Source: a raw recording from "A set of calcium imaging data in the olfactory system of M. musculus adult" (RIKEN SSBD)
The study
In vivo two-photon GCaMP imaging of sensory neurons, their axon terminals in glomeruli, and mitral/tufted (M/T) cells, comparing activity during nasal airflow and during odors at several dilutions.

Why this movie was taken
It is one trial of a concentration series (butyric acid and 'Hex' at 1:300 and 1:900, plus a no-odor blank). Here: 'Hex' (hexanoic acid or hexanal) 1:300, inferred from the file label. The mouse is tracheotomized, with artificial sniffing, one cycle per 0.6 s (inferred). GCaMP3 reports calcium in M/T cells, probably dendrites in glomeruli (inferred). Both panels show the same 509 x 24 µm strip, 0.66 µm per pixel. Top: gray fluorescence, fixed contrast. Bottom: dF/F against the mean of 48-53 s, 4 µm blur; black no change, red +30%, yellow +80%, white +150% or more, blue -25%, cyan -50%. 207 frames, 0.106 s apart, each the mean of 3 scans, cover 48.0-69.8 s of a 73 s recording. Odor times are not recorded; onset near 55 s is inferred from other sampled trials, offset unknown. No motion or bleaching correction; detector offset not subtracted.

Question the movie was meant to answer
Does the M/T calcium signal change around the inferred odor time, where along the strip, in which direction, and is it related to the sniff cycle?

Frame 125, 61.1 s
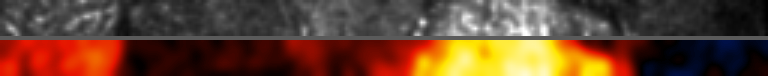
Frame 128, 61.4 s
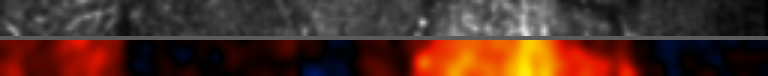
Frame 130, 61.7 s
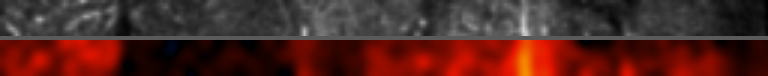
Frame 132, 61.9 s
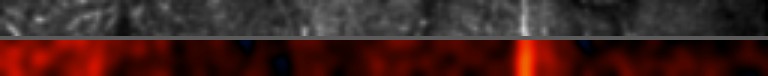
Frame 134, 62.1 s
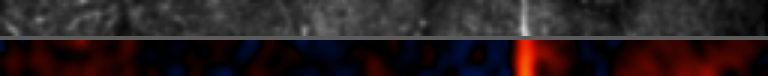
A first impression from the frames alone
One narrow process keeps its calcium for over a second after the surrounding odor-driven dendrites return to baseline. Seen in frames: at 61.9 s the core is at about 7%, while a band about 10 µm wide holds about 40%. It is still near 37% at 62.1 s, when the core is slightly below its mean, and it fades smoothly to its mean by about 63.1 s without sniff pulses. The tissue does not shift, and the notes report the same lag at 1:900. Established: GCaMP3 decay (half-time about 0.13 s, as cited in the notes) is too fast to explain this alone. Inference: it may be a single M/T dendrite with persistent firing, slow calcium extrusion or a different input, or another labeled cell type. It stands out because its neighbors under the same reporter and odor clear several times faster.

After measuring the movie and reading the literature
One nerve process outlasts the smell signal
Inside a patch of mouse olfactory bulb that switches on and off with a smell, one thin process brightens late in all four smell trials and, in both trials of one smell but in neither trial of the other, stays bright about a second longer than its surroundings.

When the odor 'Hex' is given, a patch of mitral/tufted dendrites lights up at about 55 s and goes dark soon after 61.1 s. One straight process in it stays bright. At 62.1 s it is at more than twice its resting level while tissue on its left is slightly below rest. It needs about 1.6 s to fall to a quarter; the patch needs 0.6-0.7 s, and no other responsive column exceeds 0.92 s. The first reader saw a real event, though the process is 3-5 um wide and the decay has a shoulder, not a smooth fade.

Counts limit the claim. The tail occurs in 2 of 2 Hex trials, 0 of 2 butyric acid trials and 0 of 1 blank. What holds in 4 of 4 odor trials is a late start: relative to its flanks the process is the latest of 125 column positions each time. In 2 of 2 butyric acid trials its extra signal ends during odor, before the flanks decline by half. This is one process in one mouse.

Could processing make it? Each frame averages three scans, far shorter than the delay, and all columns share that averaging. Drift is at most 0.13 um in Hex; the tail is not clipped. The lower panel's blur only widened the band. Clipping during odor may distort Hex onsets, but Bua300 is unclipped and shows the same delay.

The cause is untested. The state of the process depends on history: bright after Hex with silent flanks, but without clear excess at 59-60 s in Bua900 with active flanks. I favor slow, self-sustained activity of one dendrite, at about 0.4. The strongest evidence against it is my own test: slow calcium removal with a saturating indicator, fitted to Hex alone, reproduces 82-84% of the level at 61.9-62.3 s, and fitted to butyric acid alone matches Bua900 near noise. It fails only when one parameter set must serve both odors, and that assumes that the flanks report the input of the process. A whole-strip test in butyric acid was also weak (z 0.4 and 3.9); only the within-patch version was clear.

The nearest opened paper, PMC12044044, shows mitral bursts of about 1.5 s after tufted-cell activation in slices; PMC6597857 shows sister cells differing in timing. What is left as new is a single process in vivo that starts late in all odor trials and outlasts one odor but not the other. The likely source paper (Iwata et al. 2017) could not be read. Deciding tests: trace it to its soma, record voltage, vary odor duration, block NMDA receptors.

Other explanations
1. Slow calcium removal plus indicator saturation or a threshold (about 0.35), without persistent firing. For: fits each odor alone fairly well; late tau 0.52-0.59 s exceeds flanks. Against: no one parameter set for both odors (Hex-trained rms 0.087 on Bua900; Bua-trained 0.46-0.51 on Hex); a steep exponent is needed.

2. Later or lingering excitatory drive, such as residual odor or feedforward excitation (about 0.15). For: bump near 62.1 s. Against: a merely more sensitive cell should not be late at onset, nor lose its excess in Bua900 while flanks are at 0.117.

3. Another labeled cell type, or a process of another glomerulus with a different input (about 0.08). Not excluded; it would also void the model test above.

4. Drift, focus or display artefact (0.02).

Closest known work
Nearest: PMC12044044 (opened). In slices, activating CCK tufted-cell dendrites evokes long-lasting depolarizations with spike bursts of 1.5 +/- 0.46 s in mitral cells, largely NMDA-dependent. Same: second-long activity outlasting a brief input. Differs: slice, somatic recording, no odor, currents start within about 2 ms. Left as new: an in vivo calcium case in one process, late in 4 of 4 odor trials, outlasting odor in 2 of 4.

PMC6597857 (opened): artificial inhalation, two-photon; sister tufted cells of one glomerulus differ in latency and duration. Differs: inhalation-triggered averages of somata, not a process outlasting the odor.

PMC5890244 (opened): sister M72 M/T cells respond diversely; first sniff only.

PMC8059884 (opened): glutamate onto M/T dendrites can be tonic, rise slowly (hexanoic acid is an example) or return slowly after odor; whole glomeruli.

PMC3578271 (opened): juxtaglomerular OFF cells. Differs: this one responds from onset.

PMC6397952 (opened): ON/OFF concentration-change spikes. Differs.

PMC3610170 (opened): M/T dendrite imaging, sniff-locked when anesthetized; no lagging process in passages read.

PMC8275716 (opened): no match. Carlson 2000 PMC6772924 (mitral LLDs; title seen): not available.

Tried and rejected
Drift or focus: rejected for Hex; not fully testable in Bua. Clipping: absent from the tail; so no claim that the process lacks sniff locking (ripple slope 0.56-0.58 in clipped Hex, 0.71-0.80 in Bua). Simple low-pass, saturating and two-stage filters of flank signal: miss the Hex shoulder, though the joint two-stage fit is moderate in Bua (rms 0.024, 0.042). Slow-calcium plus Hill-saturation model: NOT rejected within an odor, fails only across odors. Whole-strip test in Bua (z 0.4 and 3.9) came out against the claim, probably because borders of other glomeruli inflate the null (maximum at x=221); the within-patch version gives about 10 and was chosen afterwards. A generic late-onset test then ranked the band first of 125 columns in 4 of 4 trials. Frame averaging (3 scans, 0.106 s) cannot make a tail or delay of several frames in one column only.

